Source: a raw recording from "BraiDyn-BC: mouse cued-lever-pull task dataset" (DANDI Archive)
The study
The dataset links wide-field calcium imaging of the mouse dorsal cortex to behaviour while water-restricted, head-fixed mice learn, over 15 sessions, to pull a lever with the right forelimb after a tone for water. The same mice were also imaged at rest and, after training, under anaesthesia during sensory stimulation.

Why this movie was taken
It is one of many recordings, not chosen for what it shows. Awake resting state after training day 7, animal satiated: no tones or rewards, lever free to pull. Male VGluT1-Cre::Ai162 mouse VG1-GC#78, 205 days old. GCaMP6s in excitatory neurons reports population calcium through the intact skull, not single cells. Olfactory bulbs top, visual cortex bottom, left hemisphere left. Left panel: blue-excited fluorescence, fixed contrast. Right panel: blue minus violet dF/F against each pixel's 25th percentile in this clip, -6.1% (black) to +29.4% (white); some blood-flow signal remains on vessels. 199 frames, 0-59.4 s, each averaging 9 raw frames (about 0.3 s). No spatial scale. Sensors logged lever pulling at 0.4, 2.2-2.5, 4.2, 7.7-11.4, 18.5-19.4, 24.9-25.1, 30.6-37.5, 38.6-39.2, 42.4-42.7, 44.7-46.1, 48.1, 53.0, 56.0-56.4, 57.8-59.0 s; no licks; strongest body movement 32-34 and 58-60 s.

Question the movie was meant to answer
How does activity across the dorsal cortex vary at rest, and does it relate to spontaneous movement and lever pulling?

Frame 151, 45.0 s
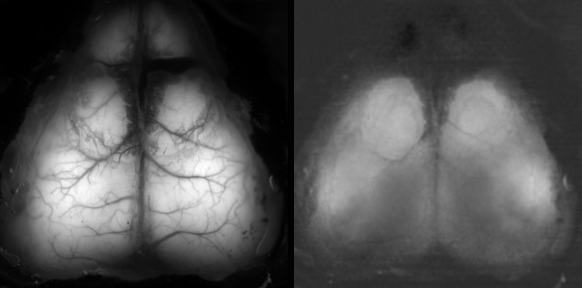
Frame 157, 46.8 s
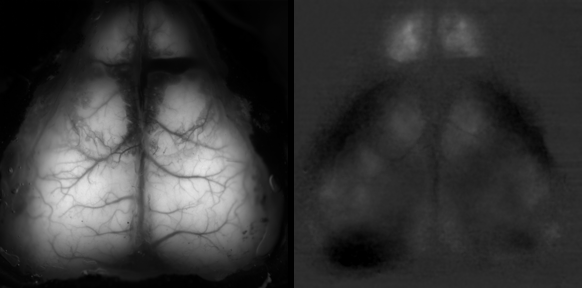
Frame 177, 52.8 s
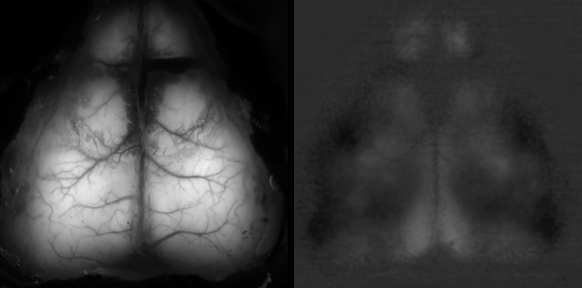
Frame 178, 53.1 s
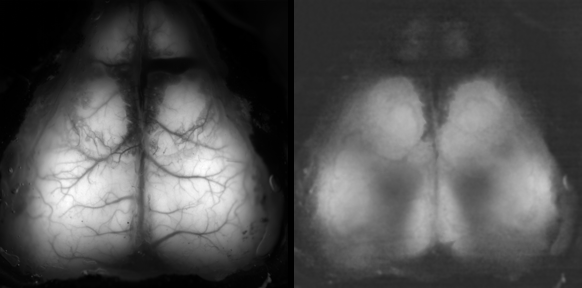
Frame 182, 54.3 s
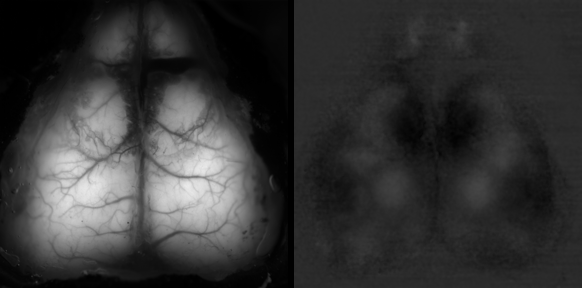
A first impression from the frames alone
A single right-sided face/barrel focus is active before a bilateral motor-lateral burst and may be a preferred starting site. At 47.4 s an isolated focus stands out in right lateral cortex while most central and posterior cortex is deeply suppressed, with no equal left partner. The bilateral motor-lateral burst follows at 48.0 s, with the 48.1 s pull. The right lateral site is also the brighter lateral site at 44.1 s, one to two steps before the 44.7 s burst, and the strongest lateral focus at 18.6 s. In a movie this symmetric, a recurrent one-sided lead is unusual. Inference: asymmetric whisker or face input could recruit both hemispheres through callosal and motor loops, or an excitable focus could trigger a discharge. The 0.3 s averaging cannot establish order.

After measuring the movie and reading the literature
One-sided touch-cortex flash before a two-sided burst
In a resting mouse, a patch of right-side touch cortex lit up without its left partner for about 0.6 s before a two-sided burst and a lever pull, but only 1 of this mouse's 36 bursts began that way, so it does not look like a usual starting site.

The focus is real, once. At 47.4-47.7 s a patch of right lateral cortex, probably whisker or face somatosensory cortex by position, is active (+6.0, +4.9%) while its left partner is below baseline (-1.9, -3.5%). The gap is 4.5-4.9 robust SD. It is present in blue fluorescence alone, violet shows no matching rise and the image does not move. Averaging nine raw frames can hide order but cannot create a one-sided patch.

Whether it drives the burst cannot be tested directly: there are no 30 Hz frames, left-face video or field potential here. What could be tested is recurrence, and this goes against a preferred starting site. Across three one-minute excerpts from this mouse, a strong right excess precedes 1 of 36 bursts. Read the other way, 1 of 9 right-sided episodes is followed by a burst within three frames, against roughly 1.8 expected from base rates. The other moments cited, 44.1 and 18.6 s, are excesses of about 1 SD or less than that scale requires. Nor is the focus alone: both frontal cortices begin to rise in the same frame. In this movie the two sides step up equally at bursts (mean difference -0.1 points, n=13), so the right excess seems to ride on top of a symmetric burst, which is an inference.

Several measurements pull the other way. A circular-shift test is borderline in the main movie (p=0.05), though it depends on this one event (p=0.27 without it). In the two task movies of this mouse, three bursts step clearly more on the right, so a lead shorter than a frame is not excluded there. In an untrained mouse a mirror-image left focus is followed 0.6 s later by a moderate frontal rise. That case also shows that the side is not fixed across animals. Conversely, in the day 9 task movie a right focus appears 2.1 s before a burst that coincides with a tone.

The best account is a brief lateralised somatosensory event near an ordinary bilateral burst. An early whisker or face part of the pull remains possible (about 18%); its cause is untested. The claim covers this mouse's three excerpts only.

The source paper does not analyse this in the passages read. The nearest paper opened, PMC6510533, shows ongoing activity to be largely bilateral, less so away from the midline, with unilateral visual responses adding to it. What remains new is one example, of modest interest.

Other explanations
Left whisker/face movement or touch as an early part of the pull at 48.1 s: about 18%. For: 0.4-0.7 s before the pull, frontal co-rise. Against: not seen before the movie's other bursts, most of them near pulls. Untested without left-face video.
Preferred initiation site or excitable focus: about 5%. For: borderline p=0.05; 3 right-dominant bursts in other sessions; the left-focus case in another mouse. Against: 1 of 36 bursts, 1 of 9 episodes. The authors report no aberrant short, large events (their Fig. S2 not viewable). LFP not available.
Static right-side gain: about 4% for this event (regression slope 0.997, focus and mirror of opposite sign), but adequate for the mild excess at 44.1 and 18.6 s.
Blood, optics, motion or processing: about 3%. Focus is in blue-only signal; violet and shift do not match. Averaging 9 frames blurs timing but cannot make a one-sided patch; the 25th-percentile baseline could add a fixed offset, not a transient.

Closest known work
Nearest: PMC6510533 (opened, passages). Same: ongoing activity in awake mice largely bilateral, bilateral correlation falling with distance from midline, bilateral fluctuations adding to unilateral responses. Differs: the unilateral responses are visual and evoked, in a task; no spontaneous lateral somatosensory focus in the passages read. Left as new: one described example of such a focus before a burst.
PMC7026117 (opened, passages): spontaneous barrel/limb sensory motifs, also in quiet wakefulness, but described as bilateral; voltage dye.
PMC5604087 (opened, passages): epileptiform events in GCaMP6 lines, anterolateral, 'nearly always bilaterally symmetric'; this focus is one-sided and lasts several frames.
PMC5174115 (opened, passages): review, callosum synchronises slow waves under anaesthesia.
PMC12307678 (opened, passages): evoked whisker laterality only.
PMC9426778 (abstract only): asymmetric whisker positioning before turns; no wide-field imaging.

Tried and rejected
Lagged ROI correlations: no right lead, right-frontal peak at lag 0 in the main movie; in rec_16131075 both sides correlate more with frontal at lags -1 to -3 than +1 to +3, without a right advantage. Wilcoxon on raw pre-burst asymmetry: main p=0.19, rec_16131084 p=0.86, rec_16131075 p=0.012 in favour of right; after regressing out the left and using a circular-shift null the last is p=0.12. Local-contrast frame counts by side mix areas and correlated frames; not used for side preference. Lowering the burst threshold to 5 adds a case of LEFT excess before a burst in the main movie (frame 122). ROIs in the other mice were placed by eye, so their episode counts are approximate. Exact cortical area not assigned: no scale or atlas overlay.

